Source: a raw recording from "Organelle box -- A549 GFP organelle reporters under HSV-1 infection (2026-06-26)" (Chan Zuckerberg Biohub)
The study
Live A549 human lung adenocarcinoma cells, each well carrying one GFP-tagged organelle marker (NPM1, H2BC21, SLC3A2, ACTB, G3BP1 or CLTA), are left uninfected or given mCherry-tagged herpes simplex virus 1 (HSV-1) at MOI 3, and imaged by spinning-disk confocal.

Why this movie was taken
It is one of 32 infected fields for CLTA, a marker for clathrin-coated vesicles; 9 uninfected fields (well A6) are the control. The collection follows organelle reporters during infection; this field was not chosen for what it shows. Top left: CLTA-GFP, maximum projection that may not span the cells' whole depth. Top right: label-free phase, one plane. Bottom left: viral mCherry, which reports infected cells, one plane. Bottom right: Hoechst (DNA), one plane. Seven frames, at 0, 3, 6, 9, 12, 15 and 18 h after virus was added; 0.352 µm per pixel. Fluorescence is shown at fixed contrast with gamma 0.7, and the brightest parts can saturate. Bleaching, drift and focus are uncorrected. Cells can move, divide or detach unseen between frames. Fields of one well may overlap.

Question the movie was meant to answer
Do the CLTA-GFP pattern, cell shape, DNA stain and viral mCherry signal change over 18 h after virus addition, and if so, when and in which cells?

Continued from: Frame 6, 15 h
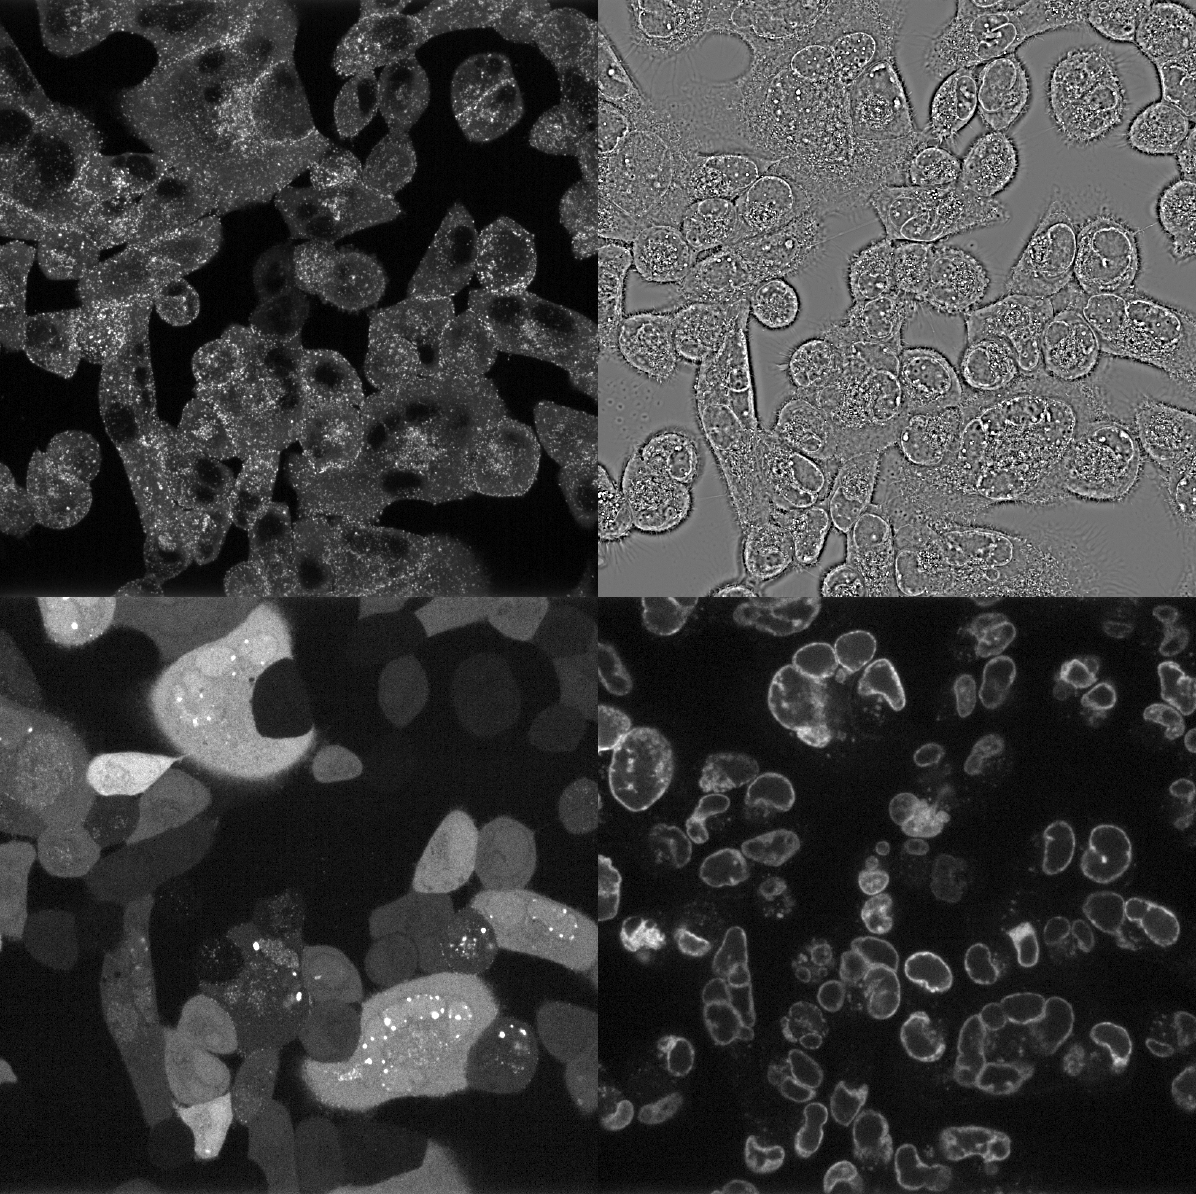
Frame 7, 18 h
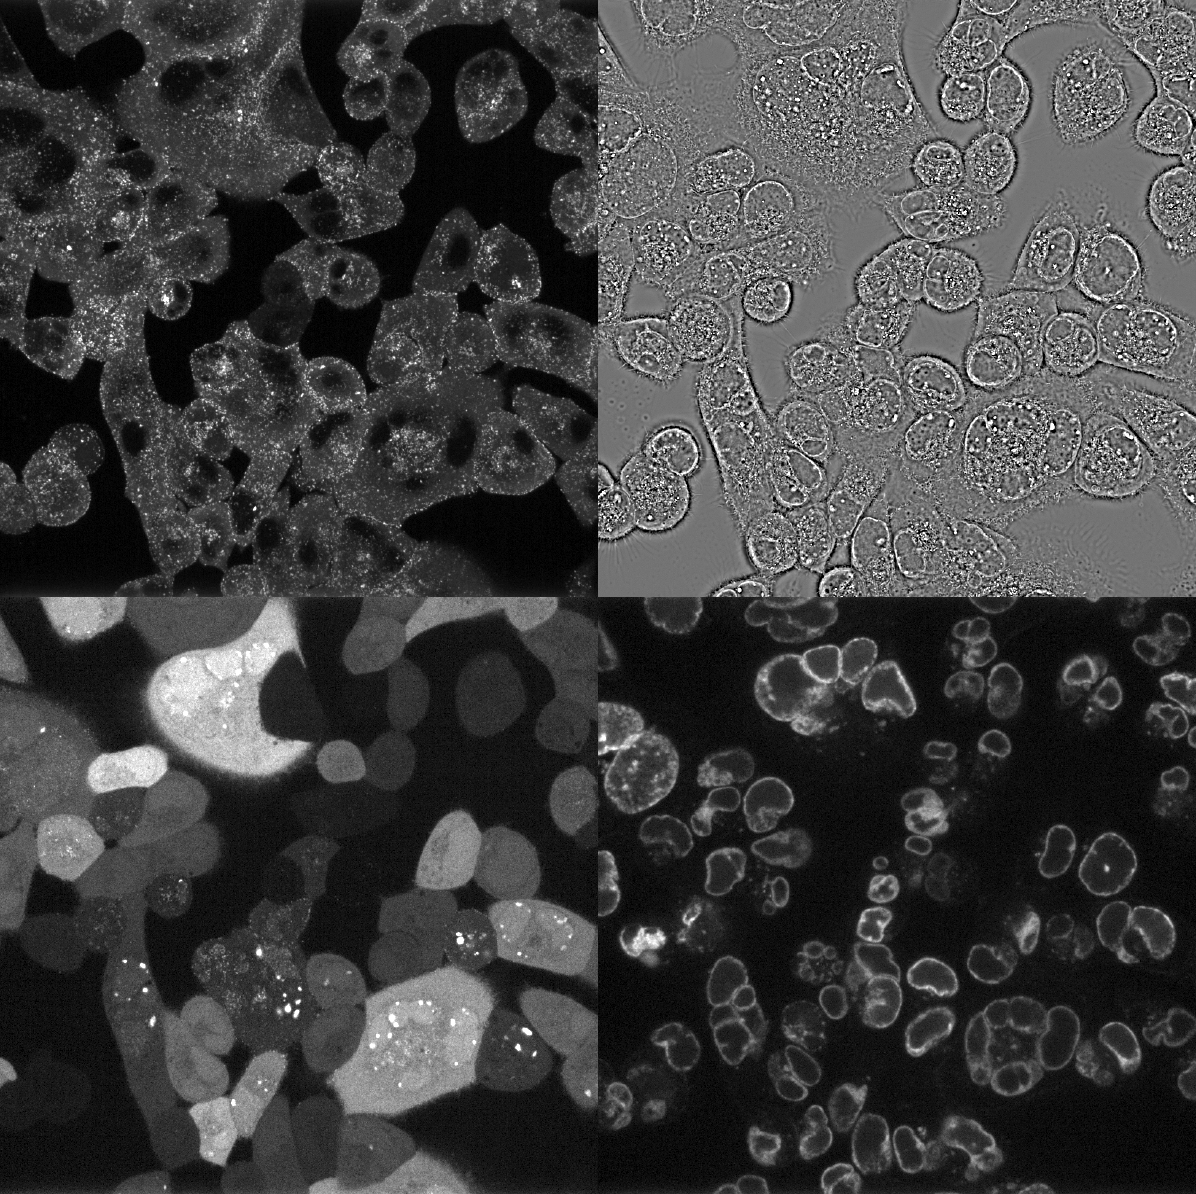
HSV-1 gene expression is still rising, and its products now collect increasingly in foci. The giant cell's mCherry brightens further, most strongly inside its Hoechst-edged nuclei, as if the reporter concentrates in replication compartments. Two cells, at left and bottom, brighten sharply. The elongated left cell gains large specks, and the central multinucleate cell adds to those it had, despite little diffuse mCherry, so speck formation does not simply follow reporter level. Assemblies and aggregates remain indistinguishable.

The small sphere now has clearly rimmed small nuclei, a compact CLTA cluster and diffuse mCherry with specks. It is alive enough to have left its abortive mitosis and is expressing viral genes. The CLTA-poor central cell also appears intact and remains nearly reporter-free, so its early nuclear shrinkage was probably not death.

The fused cell has drawn in its extension, and its nuclei ring a persistent central CLTA cluster, perhaps because their microtubule centers and Golgi have pooled. The giant cell's dense CLTA patch has now loosened. Puncta persist throughout, but compact clusters per area of cell have fallen to less than half their 0 h density, whereas uninfected fields largely keep theirs. Infection therefore probably disperses trans-Golgi or endosomal clathrin as well as remodeling nuclei and cell shape, although rounding also changes the projection. Puncta alone cannot show whether trafficking still works.

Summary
A549 cells use clathrin to bud vesicles from the plasma membrane, trans-Golgi and endosomes. HSV-1 works in the nucleus and, in other work, borrows these membranes to envelope new particles. At 0 h the sheet was confluent, with CLTA puncta, compact juxtanuclear clusters and textured chromatin. By 3 h the cells were retracting slightly, before any mCherry appeared. Viral gene expression was first detectable at 6 h in a few cells, some with Hoechst pressed into rims around dark interiors, probably replication compartments. At 9 h more than a dozen cells expressed mCherry, the sheet had split into islands with about 27% bare area, and the giant cell had probably fused with a small neighbor; by 12 h most cells were positive and a second probable fusion had gathered nuclei into a ring. From 12 to 18 h expression rose unevenly and mCherry specks multiplied. CLTA puncta persisted, but compact clusters became fewer and looser. One cell entered a disordered mitosis at 9 h, rounded, and rebuilt small nuclei by 15–18 h while turning mCherry-positive.

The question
Largely answered. Viral mCherry clearly changes: absent at 0 and 3 h, faint in a few cells at 6 h, then stronger and widespread by 15–18 h; uninfected fields show none. Hoechst changes from textured to rimmed, in scattered cells at 6 h, about half by 12 h and most by 15 h, usually but not always with mCherry; uninfected nuclei stay almost all textured. Cell shape changes too: bare area rises from about 6 to 31% by 18 h, even beside mCherry-negative cells, and two other infected fields do the same. Three uninfected fields instead fill in and stay flat, so the retraction belongs with infection, although it precedes the reporter and the control well started sparser. Compact CLTA clusters fall to less than half their initial density in three infected fields, mostly from 6 h onward, but change little in controls. That fits the Golgi dispersal reported in HSV-1-infected epithelial cells [PMC5572415], though rounding and projection depth could contribute. The three infected fields come from only two wells and the controls from one.

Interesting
1. The giant cell's rounded neighbor has a hollow nucleus from 12 h but stays dim through 18 h beside a very bright cell. Replication may proceed with little reporter expression, or its chromatin may be rearranged by stress; the rarity of hollow nuclei in uninfected fields favors infection. Staining for ICP8 and labeling new viral DNA would distinguish these.

2. Two bright cells probably fused with neighbors: the giant cell by 9 h and the lower-right cell by 12 h, whose nuclei ring a CLTA cluster through 18 h. Fusion is rare with ordinary HSV-1 [PMC5962101], so the strain or this cell line may favor it. I am fairly confident of fusion, less that microtubule centers and Golgi have pooled. Membrane dyes, centrosome and Golgi markers, and blocking glycoprotein B could test it.

3. mCherry granules appear with the first expression at 6 h, and large specks form in dim cells from 9 h as well as in bright ones. They could be viral assemblies, aggregates or lysosomal reporter. Uninfected cells lack them, so plain autofluorescence is unlikely, but I cannot rank the rest. Capsid and LAMP1 staining, photobleaching recovery and electron microscopy could.

